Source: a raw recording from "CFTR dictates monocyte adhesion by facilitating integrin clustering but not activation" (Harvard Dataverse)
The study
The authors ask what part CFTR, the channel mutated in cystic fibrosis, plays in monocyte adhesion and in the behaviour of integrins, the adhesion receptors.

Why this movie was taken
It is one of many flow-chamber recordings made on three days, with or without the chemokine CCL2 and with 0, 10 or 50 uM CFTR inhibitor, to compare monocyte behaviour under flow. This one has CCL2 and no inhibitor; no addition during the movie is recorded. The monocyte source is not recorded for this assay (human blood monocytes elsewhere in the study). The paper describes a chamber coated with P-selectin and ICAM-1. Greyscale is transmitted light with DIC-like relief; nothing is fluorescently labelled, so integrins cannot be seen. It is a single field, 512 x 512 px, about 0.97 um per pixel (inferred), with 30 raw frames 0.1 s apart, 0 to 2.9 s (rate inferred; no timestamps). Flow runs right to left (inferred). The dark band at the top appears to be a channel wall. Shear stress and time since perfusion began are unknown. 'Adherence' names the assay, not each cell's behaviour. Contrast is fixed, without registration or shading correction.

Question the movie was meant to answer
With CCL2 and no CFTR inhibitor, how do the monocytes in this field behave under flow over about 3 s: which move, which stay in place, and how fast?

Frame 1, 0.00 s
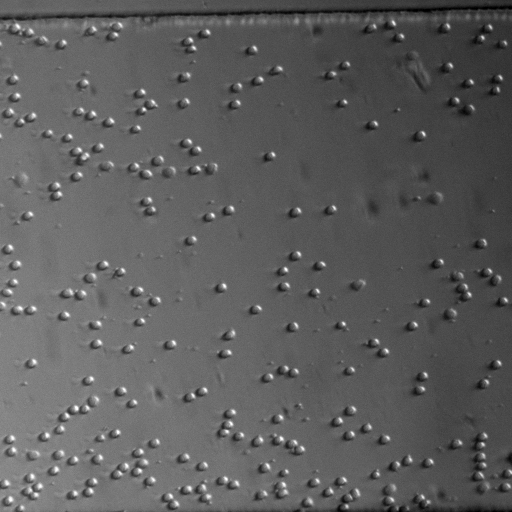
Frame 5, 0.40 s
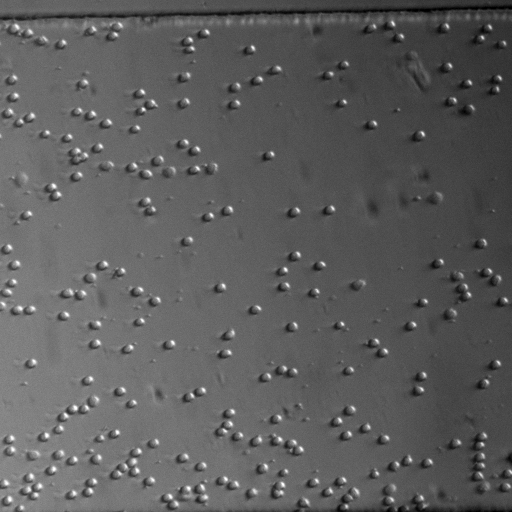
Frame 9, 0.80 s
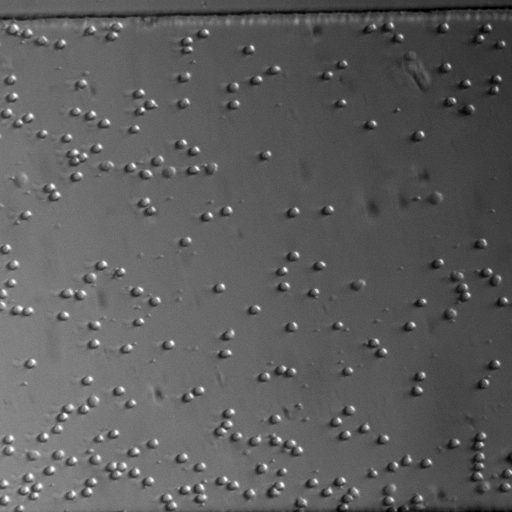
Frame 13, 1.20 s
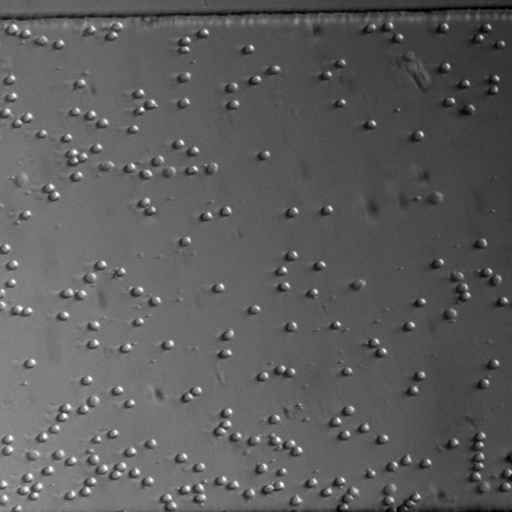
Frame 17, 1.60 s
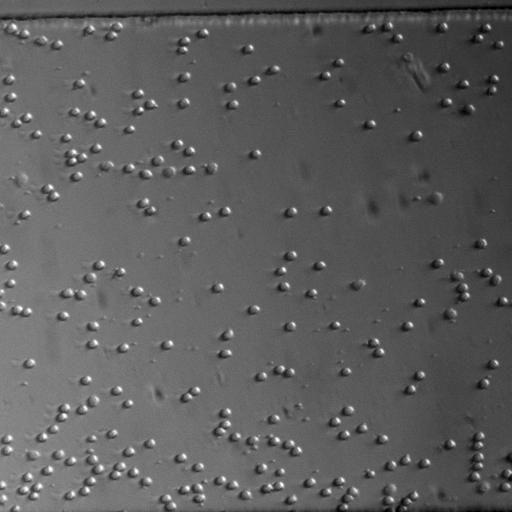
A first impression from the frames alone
A transverse file of about five monocytes creeps downstream as a unit and stays straight. Seen: about five touching cells form a line perpendicular to flow. The whole line shifts roughly 5 µm over the movie (estimated from the contact sheets) and shows little raggedness. This contrasts with the rest of the field, where touching neighbours often move at different speeds. Established: cell-to-cell capture through L-selectin/PSGL-1 usually gives strings along the flow, not across it. Inference: these cells may be coupled by cell-cell adhesion, held on an unseen fibre or ligand edge, or so alike in bond number and shielding that they keep pace. A coupled file would share drag and tethers, so its members would not count as independent rollers in a speed statistic.

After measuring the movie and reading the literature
Row of five monocytes is not one unit
A striking row of five white blood cells lying across the flow looks like one moving unit, but tracking shows the five cells travelling different distances, spread about as widely as unconnected neighbours, although weak pushing between touching cells cannot be ruled out.

At the upstream, lower corner of this field five monocytes stand shoulder to shoulder across the flow. The first reader asked whether they are coupled. The decisive biological tests (selectin blockade, a fibre label, earlier footage) cannot be run here, so cause and assembly remain untested; only motion was measured, in one file of five cells.

The file is real: spacings of 9-11 px, with a small gap splitting it two plus three. It moves a mean of 6.3 px in 2.9 s, like the median mobile cell. It is not a rigid unit. From top to bottom the cells travelled 10.2, 4.1, 3.8, 7.6 and 5.8 px, a spread that 41% of nearest-five sets match or undercut. A patch moved rigidly would have shown an SD near 0.1 px and correlations of 0.87-0.99. The fourth cell jumps alone at the start and the fifth alone near 1.0 s; the top cell jumps almost 5 px late and passes its neighbour. Mean step correlation is 0.09 (p=0.13) and rank synchrony 0.064 (p=0.21).

Several measurements point the other way. In the step at 2.2-2.3 s three of the five cells jump together, and four of five are faster after 2.1 s, against 40% of 164 other cells, although the field shows no flow pulse. Two neighbouring pairs correlate at 0.60 and 0.76, a maximum that 28% of random fives reach. The first two seconds are unusually even, but 15% of sets do as well once the window may be chosen. Touching pairs in six movies correlate weakly (0.13 transverse, 0.36 axial), possibly helped by tracker leakage. Weak pairwise coupling is therefore open; coupling of the whole file as one body is not.

The best reading is ordinary rolling: individual stop-and-go motion and microjumps on P-selectin are known, nearest in PMC4928115. That tether release causes these jumps is inferred. A carrying fibre is unlikely, though a faint static streak ends just above the file.

No projection or averaging was applied: tracks use every raw frame, with band-pass filtering. The excerpt is short (2.9 s), and the small contact sheets hide offsets of a few pixels, which could have produced the impression of a straight unit.

No other movie opened has a file of five (0 of 5); two have looser files of four that change shape. No jittered null of this field made five (0 of 300), and transverse chains outnumber axial ones in five of six movies, a post-hoc lead about geometry with few cells. The record does not mention files; the paper could not be opened. Score it low.

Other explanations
1. Weak or brief pairwise coupling by contact or flow (about 35%): for, the shared step at 2.2-2.3 s in 3 of 5 cells, pair correlations of 0.60 and 0.76, and contact pairs at 0.13 +/- 0.06 (64 transverse) and 0.36 +/- 0.08 (33 axial) against -0.01 +/- 0.03 (240 pairs at 15-30 px). Against: whole-file synchrony is not significant (p=0.13 and 0.21); tracker leakage between touching cells may contribute.
2. Rigid cell-cell adhesion of the whole file (about 2%): predicts SD near 0.1 px and correlations near 1; observed 2.65 and 0.09-0.18. Adhesion that lets cells slide is part of rival 1.
3. Fibre carrying the cells (about 1%): a faint static streak ends just above the top cell, but none is seen between cells, and neighbours pass one another. An invisible strand was not tested.
4. Ligand edge or scratch that captured the row (about 15%, for its assembly only): untested; the cells have since moved 4-10 px and share no stopping line.
5. Tracking, drift or frame artefact: made unlikely by uniform frame differences, 0.15 px drift and agreement across template sizes.

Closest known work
Nearest: PMC4928115 (passages opened): neutrophils rolling on P-selectin make forward microjumps when single tethers break. Same: abrupt forward jumps of single cells on P-selectin. Differs: mouse neutrophils at 10 dyn/cm2, tethers visible, no transverse files. What is left as new is only a description of one transverse file of five whose cells travel unequally.
PMC8230032 (passages opened): review, tether-break jumps of about 2 um; the jumps here are 1.3-4.8 px.
PMC1839892 (passages opened): leukocyte rolling is individual and jerky, with highly fluctuating velocity; a single-cell model.
PMC3281875 (passages opened): relative position of two adjacent cells changes local shear and drag, relevant to rival 1; leukocyte-tumour cell pairs, no moving file.
PMC13685610 (passages opened): later paper by the same group; passages read do not address files.
PMC3581448 (passages opened): L-selectin/PSGL-1 binding; no passage on strings.
Axial strings by secondary capture, and simulated interaction of rolling cells (King and Hammer), are recalled from memory; the searches did not find them.

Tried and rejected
Rigid unit: rejected by 5 of 5 tracks and the rigid control.
My earlier wording that every cell jumps alone: withdrawn; 3 of 5 jump at all, and three share the step at 2.2-2.3 s.
Field-wide flow pulse at 2.1-2.6 s: not seen; the field-mean step stays -0.19 to -0.25 px and the file cells do not follow it (correlations -0.45 to 0.21).
Early coherence: 5.5% at the best window, 15% after allowing for window choice.
High pair correlations inside the file: a best pair of at least 0.76 in 28% of random fives.
Template overlap: half-widths 3, 4 and 5 agree.
Higher contact-pair correlations (0.51 axial, 0.24 transverse) fell to 0.36 and 0.13 with stricter settings.
Axial chains of up to 10 at y about 21 and 502 lie on wall rows and were excluded.

